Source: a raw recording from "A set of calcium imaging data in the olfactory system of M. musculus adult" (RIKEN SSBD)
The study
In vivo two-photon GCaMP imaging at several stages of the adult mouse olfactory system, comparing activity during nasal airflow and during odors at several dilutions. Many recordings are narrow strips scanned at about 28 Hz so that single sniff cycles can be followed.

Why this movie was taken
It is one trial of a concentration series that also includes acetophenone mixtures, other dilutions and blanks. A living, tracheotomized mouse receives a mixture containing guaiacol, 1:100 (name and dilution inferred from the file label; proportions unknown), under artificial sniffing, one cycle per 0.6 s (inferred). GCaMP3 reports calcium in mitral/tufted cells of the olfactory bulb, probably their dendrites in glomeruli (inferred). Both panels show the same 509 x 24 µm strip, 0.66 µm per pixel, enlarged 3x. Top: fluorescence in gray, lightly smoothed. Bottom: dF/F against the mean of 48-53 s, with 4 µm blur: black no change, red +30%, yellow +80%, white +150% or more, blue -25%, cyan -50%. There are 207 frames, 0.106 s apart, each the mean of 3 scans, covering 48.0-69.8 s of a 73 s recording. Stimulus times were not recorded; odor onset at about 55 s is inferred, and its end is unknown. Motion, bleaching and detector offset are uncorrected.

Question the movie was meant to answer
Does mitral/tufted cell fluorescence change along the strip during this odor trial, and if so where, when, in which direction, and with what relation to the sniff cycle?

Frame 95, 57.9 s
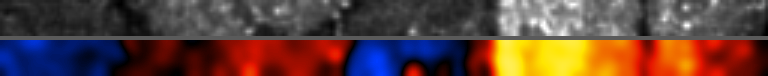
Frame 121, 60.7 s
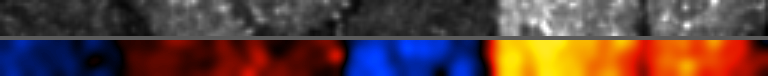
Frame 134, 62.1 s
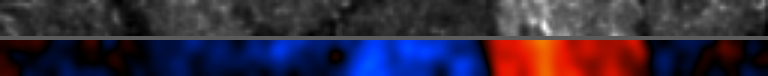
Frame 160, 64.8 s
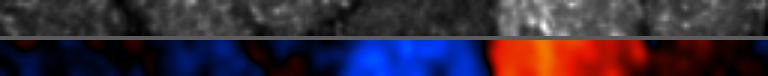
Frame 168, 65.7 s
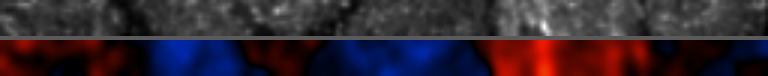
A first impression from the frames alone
Suppression crosses the first responder as a gradient: the end beside the excited neighbour goes down last and recovers first. Seen: at 57.3 s the end next to the inner part is already below baseline while the end beside the far-side neighbour is still raised. The suppression then keeps two deeper patches in the inner-side half and centre. At 66.5 s the neighbour-side third is at or above baseline while the rest is still low, and at 67.3 s the low zone is again mainly on the inner side. Known: sister mitral/tufted cells share sensory input but can differ in timing and inhibition. Inference: the domain is not one functional unit. It may contain two tuft populations, two abutting glomeruli, or local inhibition that is weaker on the neighbour side. The difference extends well beyond the 4 µm blur, but scattered light from the very bright neighbour could lift that edge during the odor. It explains the onset and recovery less well, when the neighbour is dimmer.

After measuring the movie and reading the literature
Small spots outlast suppression in one glomerulus
In one odor-sensing glomerulus of one mouse, most of the tissue lights up and then falls silent within about two seconds of odor, but the same two cell-sized spots and a strip at one edge stay bright one to three seconds longer in all 4 of 4 odor trials, so what looked like a smooth wave of suppression is mostly a few late structures.

The part that failed comes first. The first reader saw the suppression also end earlier beside the excited neighbor. In this movie all columns pass half recovery within 0.6 s, one sniff, without a steady trend, and across trials the direction is 2 of 4 each way. The deeper patches lie partly where the baseline is brightest, as uncorrected background would give.

The onset half holds. A glomerulus is a ball of neuropil where mitral and tufted cells sharing one receptor's input spread their dendrites. This domain, about 95 µm of the strip, lights up first and then falls below its airflow-driven baseline. At 57.0-57.6 s the inner part is 17-19% below baseline and the neighbor-side end 59-70% above. The order repeats in 4 of 4 odor trials, with late-decay maps matching at r = 0.92-0.96.

The shape differs from the description. A search of the whole domain finds exactly two late maxima in 4 of 4 trials, at the same positions within 1 px: spots 5-9 µm wide, joined by a strand on the far edge. Here bulk is below baseline at 57.0 s and both spots at 58.9 s. Without these structures a bulk delay of 0.2-0.8 s remains in 4 of 4.

Scattered light explains mainly the outermost 10 µm. The spots start with the bulk while the neighbor falls, and share its sniff phase, so they probably belong to this glomerulus.

Why they last longer is not settled. A slow-decay model fits the odor traces well (R2 0.93-0.97) and nearly predicts spot 1's sniff amplitude, and the late tail carries little sniff modulation; these go against sustained activity. In its favor, the same spots decay with the bulk in the blank (tau 0.6 s against 2.4-3.9 s), spot 2 keeps over twice the predicted sniff amplitude in 4 of 4, and it has a separate later hump in 2 of 4. I give longer activity about 60% and slow clearance, mainly load-dependent, about 25%. The blank excitation is too small to exclude the latter. Firing, inhibition and cell type are untested.

Averaging three scans (0.106 s) cannot create a 1-3 s delay, and the color blur was avoided. The narrow excerpt does matter: spot 1 is cut by the border, and the optical plane may include a cell from outside the glomerulus.

All this is one glomerulus in one mouse. Sister cells with different timing are known, nearest in PMC6597857, also PMC5890244. What is left as new is the fixed, repeatable layout of late elements inside a suppressed glomerulus. The source paper was not found.

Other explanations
1) Slow or load-dependent calcium clearance in thick dendrites or somata, without longer activity. For: R2 0.93-0.97, spot 1 sniff amplitude roughly as predicted, little sniff modulation on the tail. Against: tau 0.6 s in the blank, spot 2 sniff amplitude and hump. About 25%; a fixed slow clearance is less likely than a load-dependent one.

2) Scattered light from the neighbor. Matters in the outermost ~10 µm (coefficient 0.06-0.11, 4 of 4). Cannot make compact spots, one of them over 50 µm away, nor equal delay with a dim neighbor. Under 5% as the main cause.

3) Two abutting glomeruli or two large tuft territories. Against: shared sniff phase, joint first rise, compact late maxima. About 5%.

4) A graded inhibition field weaker on the neighbor side. For: a residual bulk delay of about 0.2-0.8 s (inner minimum to 294 µm) in 4 of 4. It may be out-of-focus light from the late structures. About 10%.

5) Motion, bleaching, display or averaging. Within-trial shifts at most 0.5 px in 5 of 5 movies. Excluded as the main cause.

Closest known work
Nearest: PMC6597857 (opened). In vivo two-photon imaging of sister superficial tufted and periglomerular cells of the same glomerulus shows distinct times to peak and durations. Same: cells of one glomerulus differ in timing. Differs: inhalation-triggered averages with GCaMP6f, suppression rare; no fixed late elements inside a glomerulus whose bulk is already below baseline.

PMC5890244 (opened): sister mitral/tufted cells of the M72 glomerulus show diverse excitation and inhibition, by electrodes in awake mice. Differs: first sniff only, no spatial view.

PMC3578271 (opened): juxtaglomerular cells near the glomerular border have ON, OFF and inhibited responses, and glomerular neuropil can be inhibited. Differs: synthetic dyes, all cell types.

PMC11908152 (opened): mitral/tufted glomeruli with suppression and non-monotonic concentration responses. Differs: treats each glomerulus as a unit.

PMC8059884, PMC8578712 (search abstracts only): diverse glutamate drive to mitral/tufted dendrites.

Left as new: the fixed spatial layout and repeat of the late elements in one glomerulus, 4 of 4 odor trials.

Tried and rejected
Smooth gradient as the main description: rejected; two late maxima in 4 of 4 plus a strand. Recovery gradient: rejected; direction 2 of 4 each way. Spill-over as main cause: rejected except for the outermost column. My earlier argument that spot 1's baseline sniff amplitude excludes slow clearance: withdrawn; the fitted model predicts nearly that amplitude. Fixed slow clearance for all conditions: disfavored by the blank. The offset-step spill estimate was unusable in ACP8100 (0.56-0.87 in eight columns), where the whole domain changed; its corrected inner times are not relied on. Recovery fractions for 313 µm in ACP8100 are unusable because its 'low' window is near baseline. Late-hump map: correlated between ACP8100 and GUA2700 (r 0.78), GUA100 intermediate (0.59-0.62), ACP100 none (0.16-0.19).

Tests that could not be run: cell identity, whole-cell morphology, other mice, full-load slow-clearance control, neuropil recording outside the 24 µm strip.

